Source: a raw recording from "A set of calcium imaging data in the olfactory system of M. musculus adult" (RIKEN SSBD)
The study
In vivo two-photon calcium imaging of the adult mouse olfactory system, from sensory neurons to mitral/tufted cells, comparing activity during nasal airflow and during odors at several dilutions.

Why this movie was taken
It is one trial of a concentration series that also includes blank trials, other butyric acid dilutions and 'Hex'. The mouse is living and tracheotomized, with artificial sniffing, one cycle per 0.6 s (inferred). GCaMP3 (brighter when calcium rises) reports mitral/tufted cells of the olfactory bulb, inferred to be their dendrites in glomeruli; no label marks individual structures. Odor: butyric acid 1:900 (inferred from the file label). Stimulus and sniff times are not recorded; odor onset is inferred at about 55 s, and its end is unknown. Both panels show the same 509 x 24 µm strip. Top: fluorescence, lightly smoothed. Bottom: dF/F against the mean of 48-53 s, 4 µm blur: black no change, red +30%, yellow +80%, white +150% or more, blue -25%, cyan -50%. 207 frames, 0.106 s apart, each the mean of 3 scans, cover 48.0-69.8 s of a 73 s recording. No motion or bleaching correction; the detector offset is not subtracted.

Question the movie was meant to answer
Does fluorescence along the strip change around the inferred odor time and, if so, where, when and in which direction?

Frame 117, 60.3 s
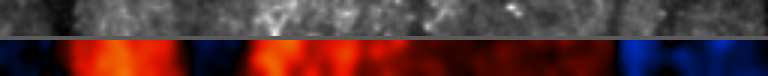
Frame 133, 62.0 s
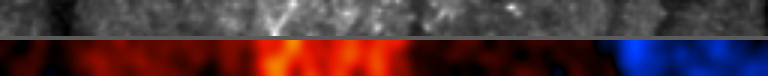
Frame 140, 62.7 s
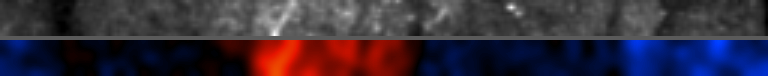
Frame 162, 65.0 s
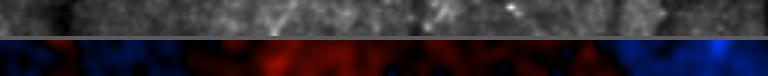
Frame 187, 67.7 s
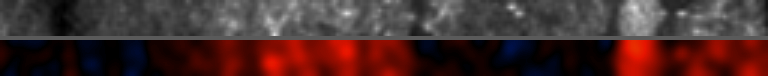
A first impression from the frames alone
Last stretch loses its sniff rhythm around the likely odor end, while the patch is about to recover. Seen: the last stretch dips during 58-61 s but still pulses to 7-10%, up to 61.1 s. It then drops to about -12% and stays almost rhythmless until about 64.8 s, when other regions still pulse. The patch was suppressed earlier and starts to recover its pulses from about 63.4 s. Inference: the last stretch may have an OFF-type suppression triggered by odor removal, or delayed inhibition, on top of the earlier post-excitation dip. This would be a different mechanism from the patch's suppression, although both shared the same initial excitation.

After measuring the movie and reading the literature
A brain region falls silent when odor stops
In one part of one mouse's smell center, in all three butyric acid trials, the pulses that follow each sniff shifted earlier during the odor, stopped at about the time the odor probably ended, and returned only 3.6 to 4.8 seconds later; why they stopped was not tested.

Three things could not be tested: odor duration never varied, valve times are missing, and no inhibition was blocked. The cause of the silence therefore remains open.

The observation itself is confirmed. The last stretch pulses with each artificial sniff before odor, is strongly excited by butyric acid from about 55.0 s, then sinks below baseline while small pulses grow until a final one at 61.12 s. At 62.1-64.3 s its sniff-frequency amplitude is 5% of baseline while neighbouring regions keep 85-114%. Motion and repeated frames are excluded. The same arrest occurs in 3 of 3 butyric acid trials and in neither the blank nor the 'Hex' trial, all from one field in one mouse. Other regions also fall near 61.2 s, so odor end there is likely but inferred.

Does odor removal trigger a new inhibition? The late-odor pulses bear on this. They come more than 30 ms early in 16 of 18 sniff windows, against 0 of 30 before odor, 0 of 6 in the blank, and 0 of 24 after return. Simulated averaging and fitting produce almost no such shift. Pulse size falls with dilution, though one trial per dose is confounded with order. The favoured reading, at about 55%, is that these pulses are odor-driven. When odor stops, they stop too, exposing a suppression of the airflow rhythm that had started earlier.

Several measurements limit this reading. An early phase could equally be the same rhythm shifted by odor, in which case its loss might be a new suppression. Inferred drive dips further just after the last pulse in 1 of 3 trials, and the floor lies below earlier troughs. Against an OFF inhibition, the final decay is not clearly faster in any of 3 trials. A delay fixed from odor onset is equally compatible with the timing. GCaMP3's insensitivity at low calcium may exaggerate the silence. Near-complete loss is also not general: other strongly excited regions keep about 60% of their rhythm.

The patch does behave differently: late in 18 of 18 late-odor windows and early in 24 of 24 return windows. That is a difference in dynamics; a different mechanism is not shown.

The likely source (Iwata 2017) could not be opened; a citing paper says it reports airflow rhythms and odor phase shifts. The nearest paper opened, PMC13066794, already shows suppression after odor in odor-excited mouse glomeruli. What remains is the sniff-resolved sequence in one region: an early-phase rhythm, an abrupt stop, 3.6-4.8 s nearly flat, and return at baseline phase.

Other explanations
1. OFF-type active inhibition triggered by odor removal (about 22%). For: silence begins within one sniff of the likely odor end; the floor is below earlier troughs; an extra dip in inferred drive in 1 of 3 trials. Against: no clearly faster decay in 3 of 3 trials and no sustained lower drive. Not excluded, because the phase shift does not by itself show that the airflow response had gone.
2. Delayed inhibition timed from odor onset (about 15%). For: duration was not varied, and onset is the same (54.98 s) in 3 of 3 trials, so a fixed delay of about 6.2 s fits equally well. Against: pulses were still growing, and other regions and the blank change near the same time.
3. Other or mixed, including motion, focus, sniff-pump stop (about 8% together). Motion, focus and pump stop contradicted by neighbours keeping rhythm and by shifts under 0.2 px in the main movie.
Contributory, not exclusive: the GCaMP3 floor. Similar floors (-26 to -30%) mean 'silent' may be 'below detection'. Untested.
Separate mechanism in the patch: not shown. But the two regions do differ. Patch pulses are late in 18 of 18 late-odor windows and early in 24 of 24 return windows; the stretch is early in 16 of 18 and in 0 of 24. This gives the reader's idea of different dynamics some support without identifying a mechanism.

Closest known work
Nearest opened: PMC13066794, mouse bulb and locust, 5 s odors, calcium in mitral/tufted dendrites of glomeruli. Same: odor-excited glomeruli are suppressed after odor, for long. It attributes OFF responses to circuit and adaptive causes without settling them in mouse. Differs: no sniff-by-sniff phase in the passages read. Left as new: the abrupt stop of an early-phase rhythm with a flat interval of 3.6-4.8 s and return at baseline phase, in one region.
PMC12506969 (opened): cites Iwata 2017 for airflow rhythm and odor phase shift. Same: the phase shift used here. Differs: no post-odor silence in passages read.
PMC8059884 (opened): suppression in mitral/tufted cells nearly always mirrored in glutamate input. Same: makes reduced input a plausible cause. Differs: scored to 500 ms after offset.
PMC7378796 (opened): sniff locking in sensory neurons and mitral/tufted cells. Differs: no post-odor loss in passages read.
PMC6397952 (opened): cells coding concentration increments or decrements; relevant to the OFF rival. Differs: spikes, concentration steps.
PMC3578271 (abstract only): juxtaglomerular cells code odor offset.

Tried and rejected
- Motion, focus or duplicated frames and a stopped sniff pump: rejected.
- No-odor event: rejected by the blank.
- Phase shift as a product of averaging, fitting or a decaying baseline: simulated, rejected. Shifts of -60 and -90 ms were recovered within about 12 ms, so the method finds a known case.
- Faster final decay as a sign of OFF inhibition: not clearly found, 3 of 3 trials. Deconvolved drive gives a brief extra dip in 1 of 3 (1:100), so this rival is kept.
- Dose-dependence of silence length: return peak is latest at the weakest dilution (65.99 s against 64.83 s twice), with n = 3 confounded by trial order; no claim.
- Parallel case: Hex region B keeps only 0.28 of a weak rhythm after offset, but region A in the same trial keeps 0.61 and A in butyric 1:900 0.63. So a near-complete loss after odor is not general to strongly excited regions.
- Phase measured against region C: rejected because C itself is delayed during butyric acid; each region's own baseline is used.

